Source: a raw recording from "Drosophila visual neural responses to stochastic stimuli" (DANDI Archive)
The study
The authors image neurons of the motion-detection circuit in the optic lobe of living fruit flies during visual stimulation, and alter ion channel expression in single cell types to ask how the timing of excitatory and inhibitory inputs sets the speed tuning of motion detection.

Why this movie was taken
It is one of many recordings collected to measure visual responses of individual cell types in control and manipulated flies. This is a control fly (Mi1_GC6f, female, no manipulation listed). Mi1 neurons, excitatory medulla inputs to the light-edge motion detector T4, carry GCaMP6f, which brightens as calcium rises. Two-photon imaging (930 nm), one grey fluorescence panel. The clip is an excerpt (raw frames 2845-3624 of 10105), 4 raw frames averaged per movie frame, about 0.31 s apart, 0 to 59.69 s; times assume 13 Hz, as the file's series header says 3 Hz (taken to be an error). Smoothed by 1 px, fixed contrast, enlarged 2x. Stored frames appear already motion-corrected, so black margins or jumps can occur; bleaching is uncorrected. Uniform flicker or horizontal stripes are probably stray stimulus light. Scale, orientation and the stimulus during this clip are not recorded. The clip was not chosen for its content and may be uneventful.

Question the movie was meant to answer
Does calcium in control Mi1 neurons change during a visual-stimulus session, and if so, where and with what time course?

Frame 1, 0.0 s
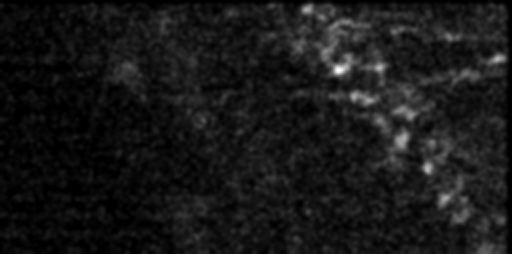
Mi1 neurons repeat once per column across the medulla, so each cell samples one point of visual space. In other work, photoreceptors drive L1, L1 releases glutamate onto Mi1 through inhibitory chloride channels, and the sign flips: when light brightens, L1 hyperpolarizes, Mi1 is released from inhibition, depolarizes and admits calcium. Mi1 then releases acetylcholine onto T4 dendrites in layer M10, one of the excitatory inputs whose timing relative to inhibition sets T4's speed tuning. This control fly shows how Mi1 calcium behaves with its normal channels, the reference for cells with altered channel expression.

Here the Mi1 arbors form an oblique chain of separate, roughly regularly spaced clumps, probably the arbors of neighbouring columns within one medulla layer. Thin processes leave the chain toward the near edge of the tissue, and are likely the axons that join Mi1's layers; which layer this is cannot be told from the frame. The faint patches on the far side could be dimmer or out-of-focus Mi1 processes.

GCaMP6f is uneven, with one clump at the upper part of the chain brightest. A single frame cannot separate higher calcium from more indicator or better focus, so this is only a starting level, not evidence of a response.

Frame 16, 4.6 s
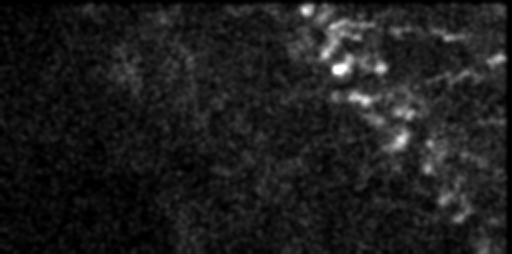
Calcium probably rises together in most Mi1 arbors of the upper chain, soon after a visual stimulus starts. Stray light begins to flicker in the tissue-free background at about 2.8 s, and GCaMP6f steps up at 3.4 s. By 3.4-4.6 s the brightest clump has gained at least 40%, the lower end of the strand above it about half, the top-edge clump and the near-edge partner of the brightest clump 20-30%, and the paired mid-chain arbor about 15%. The next arbor down gains only late, and the lowest ones hold steady or fade a little.

A joint rise across neighbouring columns, following the flicker by about half a second, fits Mi1 cells being driven by changing light over a shared region, with L1 inhibition repeatedly lifted and calcium entering. Calcium staying up for over a second suggests continued entry. Stray light itself is too weak to explain it, because the background level hardly changes, and a focus tilt is unlikely to start just then, though neither the stimulus nor its timing is recorded.

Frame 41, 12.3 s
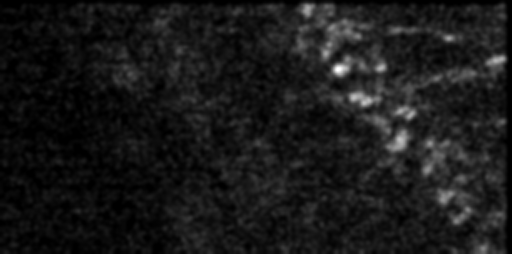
Calcium in the upper Mi1 columns first climbs to a shared peak and then falls together within about a second. GCaMP6f in the brightest clump, its partner, the top-edge clump, the strand and the paired mid-chain arbor is highest at about 6.2-6.8 s, and the near-edge mid-chain clump peaks a little later, at 7.4-8.0 s. Most of these arbors then drop between 8.0 and 8.9 s, and stay near their starting level to 12.3 s. The arbor below the pair keeps part of its gain, and the lowest arbors show no lasting change.

The stray stimulus light stops flickering at about 7.7-8.0 s, so the fall most simply reflects the end of a stimulus of about 5 s: the drive to Mi1 ends, calcium entry slows, and pumps and indicator decay clear the signal. The return to a flat baseline argues against bleaching, which would not level off at the starting value. A focus shift is a weaker explanation, because separate arbors rise and fall with the flicker.

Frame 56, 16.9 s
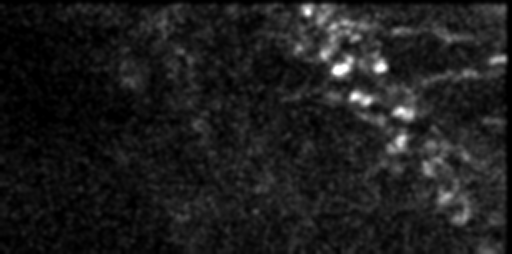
Calcium rises again across the upper Mi1 columns, about 10 s after the previous rise and again with flickering stray light, which returns at about 12.9 s. GCaMP6f in the brightest clump gains from 13.2 s, and by 14.2 s the top-edge clump, strand, partner and paired mid-chain arbor are all up as well. Several of them sag near 15.1-15.4 s and then climb to 16.6-16.9 s, when the partner strengthens most. The near-edge mid-chain clump is the exception, holding low until about 15.4 s and brightening clearly only at 16.9 s. The arbor just below it flares at 12.9 s without holding the gain, and the lowest arbors show no lasting rise.

A second rise with the same delay after the flicker makes a visual response the likeliest reading and argues against bleaching or spontaneous drift. The Mi1 columns probably share one stimulus that repeatedly lifts L1 inhibition. The sag within the epoch could reflect the stimulus itself or brief adaptation, and the late gain of one clump may be weaker or slower input.

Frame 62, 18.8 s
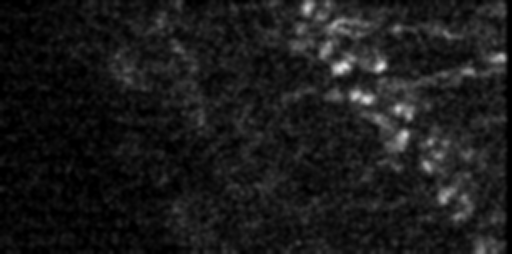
Calcium in the upper Mi1 columns passes a brief shared high and then falls together. GCaMP6f in the brightest clump, the strand, the top-edge clump and the near-edge mid-chain clump is high at 17.2-17.5 s, and all drop at 17.8 s. The near-edge partner of the brightest clump, already easing by 17.5 s, drops with them. The brightest clump falls by about a tenth at that step and then to nearly 30% below its high by 18.8 s, though its core is clipped in the picture, so its early loss is easy to miss. The paired mid-chain arbor rebounds for one frame at 18.2 s before weakening. The lowest arbors show no lasting change.

The stray stimulus light stops at about 17.8 s, so the common fall fits the end of the drive to these cells. A loss over about a second is what slowing calcium entry, pumps and GCaMP6f decay would produce. Shared timing points to one input reaching several columns, with small differences between arbors no larger than their frame-to-frame variation.

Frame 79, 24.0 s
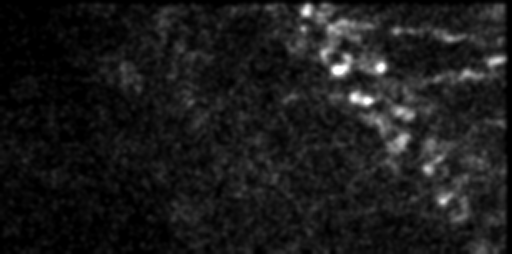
Calcium in the upper Mi1 arbors sinks to a low and then steps up together for the third time. GCaMP6f in the brightest clump is lowest at about 20.6-21.2 s and edges up from then, the other upper arbors lie flat until about 23.1 s, and the arbor below the pair is also low. Stray stimulus light starts to flicker at about 22.8 s, and from 23.4 s the brightest clump, its partner, the strand and the paired mid-chain arbor climb, with the top-edge clump following at 23.7 s. All remain high at 24.0 s. The near-edge mid-chain clump rises to 23.7 s and slips back at 24.0 s, and the lowest arbors give no lasting gain.

The upper axon-like process brightens from 23.7 s and the lower one by 24.0 s, as expected if graded depolarization admits calcium along axons as well as arbors. The repeated delay of about half a second after the flicker fits a stimulus-driven response, perhaps through relief from L1 inhibition. The upper arbor's sharper ring at 24.0 s suggests that focus adds a little, but the rise had already begun several frames before.

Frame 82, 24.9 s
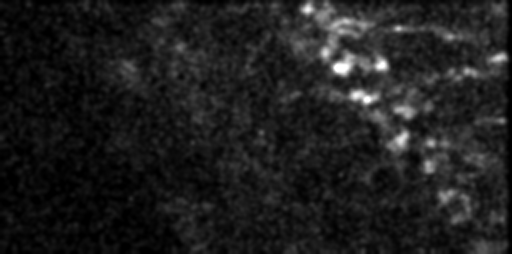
Calcium in the upper Mi1 arbors stays high while the stray stimulus light continues to flicker. The brightest clump, its near-edge partner, the top-edge clump and the paired mid-chain arbor all hold their strong GCaMP6f signal through 24.9 s, and the strand still gains slightly. The upper arbor's sharp ring is already lost by 24.3 s while these clumps stay bright, so a focus change does not explain their level.

Holding this level for nearly a second suggests that entry roughly balances clearance, as expected if these Mi1 cells are repeatedly depolarized while L1 inhibition is lifted, though slow indicator decay contributes. The two axon-like processes are also raised over these frames, the upper one most at 24.6 s, so calcium probably rises along the cells and not only in the arbors. The near-edge mid-chain clump brightens only at 24.6 s and falls back, so it shows no sustained response, and the lowest arbors vary without a lasting gain.

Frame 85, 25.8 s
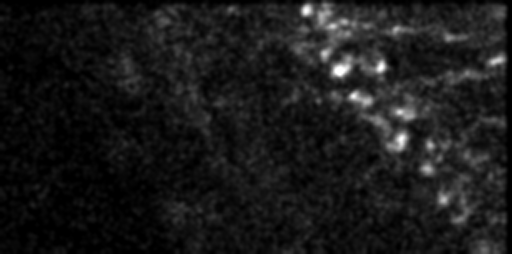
Calcium in the upper Mi1 columns eases together from its early high, although the stray stimulus light still flickers. Between 24.9 and 25.5 s GCaMP6f falls by about a fifth in the brightest clump and in the paired mid-chain arbor. Its partner dips sharply at 25.2 s and then recovers most of its loss, and the brightest clump partly recovers at 25.8 s, whereas the paired arbor stays low. The brightest clump looks steadier than it is, because its core is clipped in the picture. The arbor further down the chain dips at 25.2 s and regains its level.

In other work Mi1 calcium peaks at light onset and then relaxes to a plateau, partly because C2 inhibitory feedback trims its gain (PMC13211874). A shared sag during an ongoing stimulus could reflect such adaptation or a weaker stretch of the stimulus itself. Because neighbouring arbors ease in the same frames, these data do not show L1 inhibition returning to one column alone. The axon-like processes remain visible.

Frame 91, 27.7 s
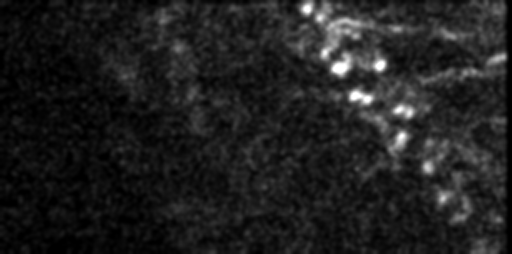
Calcium climbs again across the upper Mi1 columns to a shared high at 27.4-28 s, late in the same stimulus epoch. GCaMP6f in the paired mid-chain arbor is lowest at 26.5 s and gains about half its level by 27.7 s, its highest so far. The brightest clump dips only at 26.5 s, and it, the strand above it and its near-edge partner all build over the same second. The top-edge clump is high from 26.5 s on. The near-edge mid-chain clump joins from 27.1 s and is brightest at 27.7 s. The arbor below the pair stays level, and of the lowest arbors one is brighter at 27.7 s.

Stray stimulus light still flickers to about 27.7 s, so renewed entry outpacing clearance probably reflects the ongoing stimulus, with L1 inhibition lifted in several columns at once. The joint build-up argues against independent column inputs. A background level that hardly changes and lower arbors that barely join argue against stray light as the source. The sharper strand suggests a small focus contribution.

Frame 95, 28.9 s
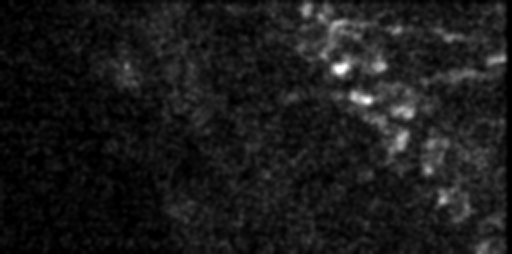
Calcium falls across the upper Mi1 columns within about a second, as the stray stimulus light stops flickering near 27.7-28.0 s. GCaMP6f in the near-edge partner of the brightest clump and in the paired mid-chain arbor holds through 28.0 s, then drops by 28.3 s and is lower still at 28.9 s. The top-edge clump loses almost half its signal by 28.9 s. The near-edge mid-chain clump loses its brightness from 28.0 s, so its gain at 27.7 s was brief. The brightest clump looks only modestly smaller, but display clipping hides a loss of about a fifth.

A common decline at this speed, just after the stimulus light ends, fits the drive to several Mi1 columns stopping, calcium entry slowing, and pumps and indicator decay setting the rate. It repeats the falls after the two previous flicker epochs. The arbor below dims mainly at 28.9 s and the lowest ones change little. That last frame is also softer, with a more diffuse lower axon-like process, so focus may add slightly to the final drop.

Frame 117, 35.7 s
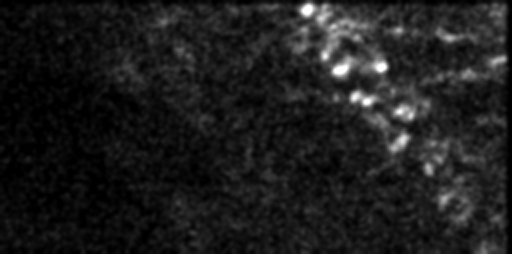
Calcium in the upper Mi1 columns lies low between stimuli and rises together again near the end. From 29.2 to 32.6 s GCaMP6f in the brightest clump, its partner and the top-edge clump varies little around the low level, the brightest easing slightly. The paired mid-chain arbor does not drop with them: it stays raised until about 32.6 s and falls only at 33.2-33.8 s. The arbor below it creeps up, with a single-frame high at 32.3 s. Stray stimulus light returns at about 32.9 s. The brightest clump makes a small early gain, and then it, its partner, the top-edge clump, the paired arbor and the near-edge mid-chain clump climb over 34.2-34.8 s and are strong at 35.7 s.

This fourth joint rise fits a stimulus-driven response, with L1 inhibition lifted over several columns, but its half-rise comes about 1.6 s after the flicker begins, later than before. The raised signal in the pair and the arbor below between stimuli may be spontaneous depolarization, slow decay or a slightly different depth, so it is weak evidence for separate inputs.

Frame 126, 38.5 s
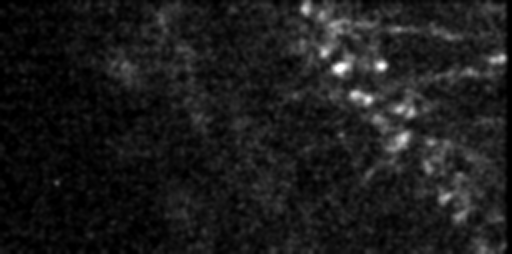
Calcium in the upper Mi1 columns holds a shared plateau while the stray stimulus light flickers, then falls together once it stops. GCaMP6f in the brightest clump and the paired mid-chain arbor stays high through 38.2 s, and the top-edge clump varies around its high to 37.8 s. The near-edge partner is strongest at 36.0-36.6 s and eases a little before the rest. By 38.5 s all four are clearly lower. The near-edge mid-chain clump only flickers below its 35.7 s level, so its brightening there was not sustained.

The flicker ends near 37.5 s and the common drop follows within about a second, as after earlier epochs. A plateau of two to three seconds suggests calcium entry matching clearance while the cells are repeatedly depolarized, and the fall suggests that drive ending, with adaptation perhaps explaining the partner's earlier decline. The arbor below the pair and the lowest arbors show no lasting change. The upper axon-like process looks more continuous at 38.5 s, so focus may contribute slightly, but the arbors fall in the same frames as before relative to the light.

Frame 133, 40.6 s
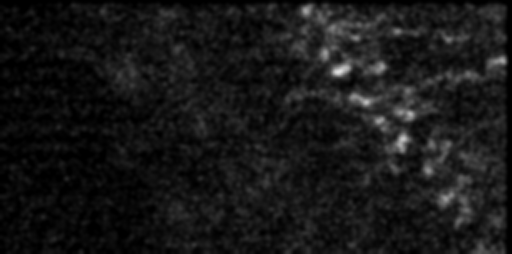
Calcium in the upper Mi1 columns finishes falling to its low level between stimuli. The top-edge clump is already low by 39.1 s, while GCaMP6f in the brightest clump declines over about two seconds, from 38.8 s to a low at 40.6 s, and loses more than display clipping lets the eye see. The near-edge partner holds near its reduced level to 39.4 s before fading. The paired mid-chain arbor weakens from 39.4 s and is lowest at 40.6 s.

This pace fits calcium entry having stopped with the stimulus while pumps clear the ion, with some arbors emptying more slowly than others. However, the near-edge mid-chain clump, the arbor below the pair and the lowest arbors, which barely follow the stimulus, also dim at about 40.0-40.6 s, and a thin process on the far side of the paired arbor becomes clearer at 39.1-39.4 s and again at 40.6 s. A small shift in focus or position therefore probably contributes to the last part of the fall, and the arbors' lowest values should not be read as calcium alone.

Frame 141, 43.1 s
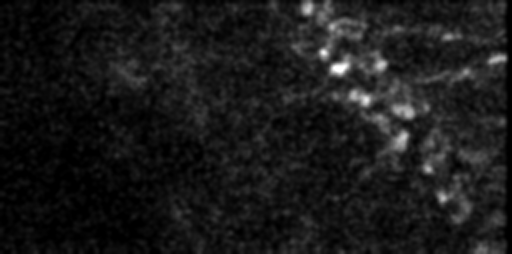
Calcium in the upper Mi1 columns stays low between stimuli and only begins to rise at the end. GCaMP6f in the paired mid-chain arbor recovers from its dip by 41.5 s and then fluctuates about its usual resting level, falling back at 42.5-42.8 s. The arbor below it and one of the lowest arbors recover from the same dip, so this early change is probably a return of focus or position more than a response in one column. The brightest clump varies without a trend until 42.5 s, and the top-edge clump and the near-edge partner stay flat.

Stray stimulus light starts to flicker again at about 42.8 s, and at 43.1 s the brightest clump, its partner, the strand's lower end and the top-edge clump all gain. That joint step, with the same short delay as before, probably marks calcium entering again as the stimulus lifts L1 inhibition over several columns. The upper arbor's ring and the lower axon-like process are also sharper at 43.1 s, so focus may exaggerate a rise that so far rests on one frame.

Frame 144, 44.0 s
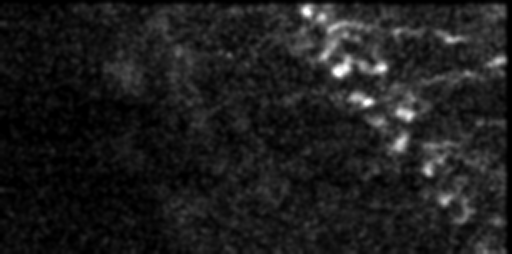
Calcium in the upper Mi1 columns continues to rise together, so the step at 43.1 s was the start of a sustained response. The brightest clump keeps gaining GCaMP6f signal, including at 43.4 s when the upper arbor's ring blurs, and the top-edge clump climbs steadily to 44.0 s. The near-edge partner strengthens by 43.7 s and holds, and the near-edge mid-chain clump brightens at the same time. Stray stimulus light flickers throughout, so calcium entry is probably outpacing clearance in several columns while the stimulus repeatedly lifts L1 inhibition.

The paired mid-chain arbor gains only slightly, with its two halves trading brightness, and the arbor below it fluctuates. At 44.0 s the upper strand, the upper axon-like process and a thin process beside the lower arbors all sharpen together, and the tissue is slightly displaced. Motion or focus therefore probably adds to that last frame, but the gains in the main clumps had already built over the frames before it.

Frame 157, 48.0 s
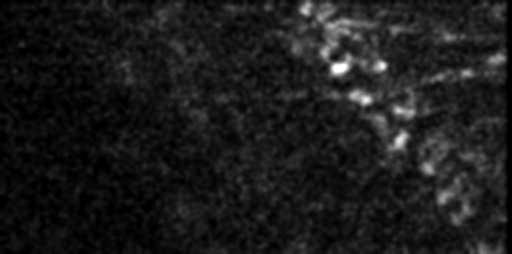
Calcium in the upper Mi1 columns holds high, climbs to a shared peak near 46.5-46.8 s and then begins to fall. The brightest clump stays strong throughout, which fits entry balancing clearance while that cell is repeatedly depolarized, though display clipping hides its small peak. The top-edge clump and the strand build from about 45.5 s to the peak and weaken from 47.1 s. The near-edge partner is high over 45.8-46.8 s, and the near-edge mid-chain clump holds to 46.8 s before dropping at 47.4-48.0 s.

Stray stimulus light flickers until about 47.7 s, so most of this interval is probably one sustained visual response, with the peak late in the epoch as in earlier ones. The decline starts slightly before the light stops, which could reflect adaptation or a weaker end of the stimulus. The paired arbor changes little and its halves trade brightness. The arbor below the pair gains briefly with the peak, and the lowest arbors show no lasting gain. A thin far-side process appears at 44.6 s and 48.0 s, so small focus shifts add variation.

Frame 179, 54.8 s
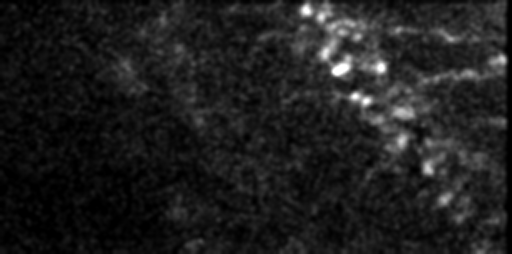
Calcium in the upper Mi1 columns falls to its low level between stimuli and then steps up together for the sixth time. GCaMP6f in the paired mid-chain arbor drops by 48.6 s, the near-edge partner by 49.5 s, and the brightest clump last, reaching its low near 50.2 s. All then vary about their resting level to about 52.6 s, with the brightest clump edging up late. Stray stimulus light returns at about 52.9 s, and at 53.5 s the brightest clump, its partner, the top-edge clump, the strand and the paired arbor all rise. All except the paired arbor, which dips again at 53.8 s, stay high to 54.8 s, as if the stimulus repeatedly lifted L1 inhibition over neighbouring columns.

The lower axon-like process also brightens at 53.5 s. The arbor below the pair is low near 50.5 s and only partly recovers, while the uppermost of the lowest arbors is raised over 53.5-54.8 s, so the response may reach further down the chain, weakly. The far-side process beside the pair, clear at 52.6 s, fades and the strand changes form, so focus contributes to detail but does not explain a rise timed to the light.

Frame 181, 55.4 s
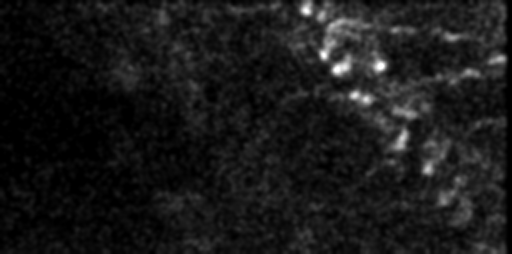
Calcium in the upper Mi1 columns stays high at 55.1 s, and a dip at 55.4 s is shared by several arbors but rests on that frame. GCaMP6f in the brightest clump, the lower end of the strand and the top-edge clump drops by about a fifth at 55.4 s, whereas the near-edge partner, already eased a little from 54.8 s, holds. The paired mid-chain arbor dips at 55.1 s, mostly in its near-edge half, and does not gain, which is within its usual flicker. The stray stimulus light is still flickering, so a true end of the response is not expected yet.

A focus or position shift is at least as likely as a pause in calcium entry. By 55.4 s the upper strand has resolved into a sharp arch, the near-edge mid-chain clump has narrowed to a dimmer bar, and the arbor below the pair looks more compact. Changes of form across several arbors within 0.6 s suggest a different slice through the same processes more than coordinated calcium changes.

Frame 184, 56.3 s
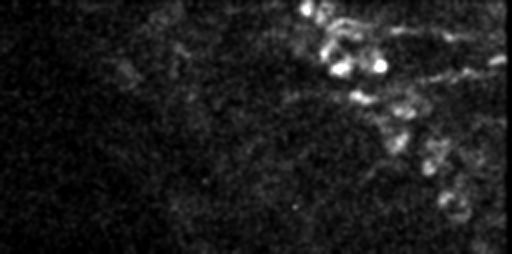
Calcium in the upper Mi1 columns is high again and reaches one of its strongest levels, with the stray stimulus light still flickering. GCaMP6f in the brightest clump has recovered by 55.7 s and is near its maximum at 56.0-56.3 s. The near-edge partner rises by about a third from 55.4 to 56.3 s, its highest value so far, and the top-edge clump climbs over the same frames. The paired mid-chain arbor gains by 56.0 s before easing. A joint rise late in the stimulus fits calcium entry outpacing clearance in neighbouring columns while L1 inhibition is repeatedly lifted.

The near-edge mid-chain clump also regains signal, but partly as its bar resolves into two spots. The uppermost of the lowest arbors remains raised, a weak sign that the response extends down the chain. A faint loop appears around the partner from 56.0 s, and one of the lowest arbors sharpens into a ring at 56.3 s, so a small focus or position shift probably adds to the detail. It is less likely to explain the partner's large gain.

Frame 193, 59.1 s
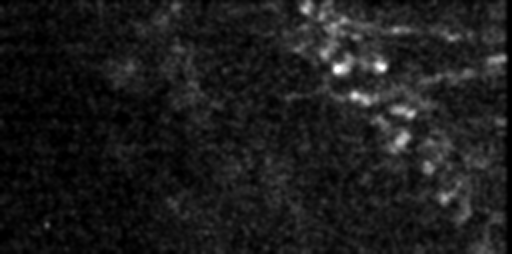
Calcium in the upper Mi1 columns stays high to about 58.2 s and then falls together as the stray stimulus light stops flickering. The near-edge partner keeps most of its GCaMP6f signal to 58.2 s, then dims at 58.5 s and stays lower at 59.1 s. The top-edge clump and the strand weaken over the same frames, while the brightest clump holds to 58.5 s and loses signal at 58.8-59.1 s. The paired arbor varies and is weaker at the end. The order differs by only a frame or so between arbors, too little to show separate inputs.

This repeats the falls after the earlier epochs and fits the drive to Mi1 ending, with calcium entry slowing and pumps and indicator decay clearing the signal over about a second. The near-edge mid-chain clump and the arbor below the pair mostly fluctuate. One lowest arbor loses its ring by 56.6 s, so its sharpening at 56.3 s was no sustained response. At 59.1 s the upper strand loses its arch while the far-side process beside the pair is clearer, so focus probably exaggerates the last drop.

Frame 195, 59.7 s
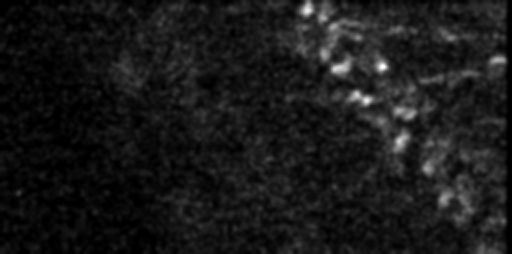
Calcium in the upper Mi1 columns has largely returned to its level between stimuli as the clip ends. GCaMP6f in the brightest clump drops further at 59.4 s and is near its resting level at 59.7 s, which fits calcium entry having stopped. Its near-edge partner and the top-edge clump also dip at 59.4 s and then regain a little. The near-edge mid-chain clump dims slightly from 59.4 s, the halves of the paired arbor trade brightness, and one lowest arbor brightens for a single frame. The upper strand's arch returns as the far-side process beside the pair fades, so focus contributes to these last small changes.

Over the minute, the upper columns rise and fall together six times, about every 10 s. Each rise begins within about 0.5-1.5 s of flickering stray light appearing and ends within about a second of its stopping. A shared visual drive, probably through repeated relief from L1 inhibition, explains this better than spontaneous drift or focus. The stimulus itself is not recorded, and the response weakens down the chain.

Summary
Mi1 neurons repeat once per medulla column. In other work, L1 glutamate probably inhibits Mi1 through chloride channels (PMC6823504); light lifts that inhibition, and Mi1 depolarizes, admits calcium and excites T4. Here GCaMP6f shows a chain of arbors, probably neighbouring columns in one layer, with axon-like processes toward the near edge. Calcium in the upper arbors rose and fell together six times, about every 10 s: high at roughly 3.4-8, 13.5-18, 23.4-28, 34.5-38, 43-48 and 53.5-58.5 s, and low between. Each high period matched about 5 s of flickering stray light in the tissue-free background, from about 2.8 to 8 s in each 10 s, so repeated stimulus epochs probably drove it. Responses were strong in the upper chain, modest in mid-chain and weak or absent in the lowest arbors. Small focus shifts and frame-to-frame noise add to single-frame changes.

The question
Yes, most probably. GCaMP6f in the upper arbors changes with a 10 s cycle that follows the stray stimulus light. From the gaps to the flicker epochs, signal rises on average by about 56% in the top-edge clump, 47% in the near-edge partner, 38% in the strand and at least 34% in the brightest clump, whose core is clipped. The paired and near-edge mid-chain arbors gain about 15-18%, and the axon-like processes about 10-25%. The upper arbors reach half their rise about 0.5-1.5 s after the flicker starts and half their fall mostly 0.5-1 s after it stops. Compare 1.5 s with 4.6 s, or 32.3 s with 35.7 s. The background level hardly changes and in-plane motion does not follow the cycle, so neither stray light nor drift explains it; a stimulus-locked focus tilt is not excluded but is unlikely. The stimulus is not recorded and 0.31 s averaging hides fast kinetics, so an exact latency and the response to light increments cannot be given. In another control fly the flicker also alternates about every 5 s, but calcium is highest in the second after it ends, so the phase of the response differs between recordings.

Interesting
1. The response has two shapes. The brightest clump steps up within about a second, whereas the top-edge clump and the partner also keep building for about 3 s. Indicator saturation or clipping in the brightest clump, slow calcium accumulation, or different inputs such as C2 feedback, which limits Mi1 gain in other work (PMC13211874), could explain it. Confidence is moderate for the shapes, low for the cause. Unclipped recordings under repeated identical stimuli, with C2 silenced, would test it.

2. Between stimuli at 29-33 s the paired mid-chain arbor stayed raised and the arbor below it crept up, while the upper arbors were low. Spontaneous depolarization in those columns, slow decay or a different depth are possible. It happened in one gap only, so confidence is low. Recording in darkness with a calcium-independent red marker would separate these.

3. The response fades down the chain: the two lowest arbors change by only 2-3%, within noise, and the one above them by about 9%. They may view a region with little stimulus, carry less indicator or lie at a poorer depth. Confidence is high for the gradient, low for the reason. Receptive-field mapping and volumetric imaging would distinguish these.

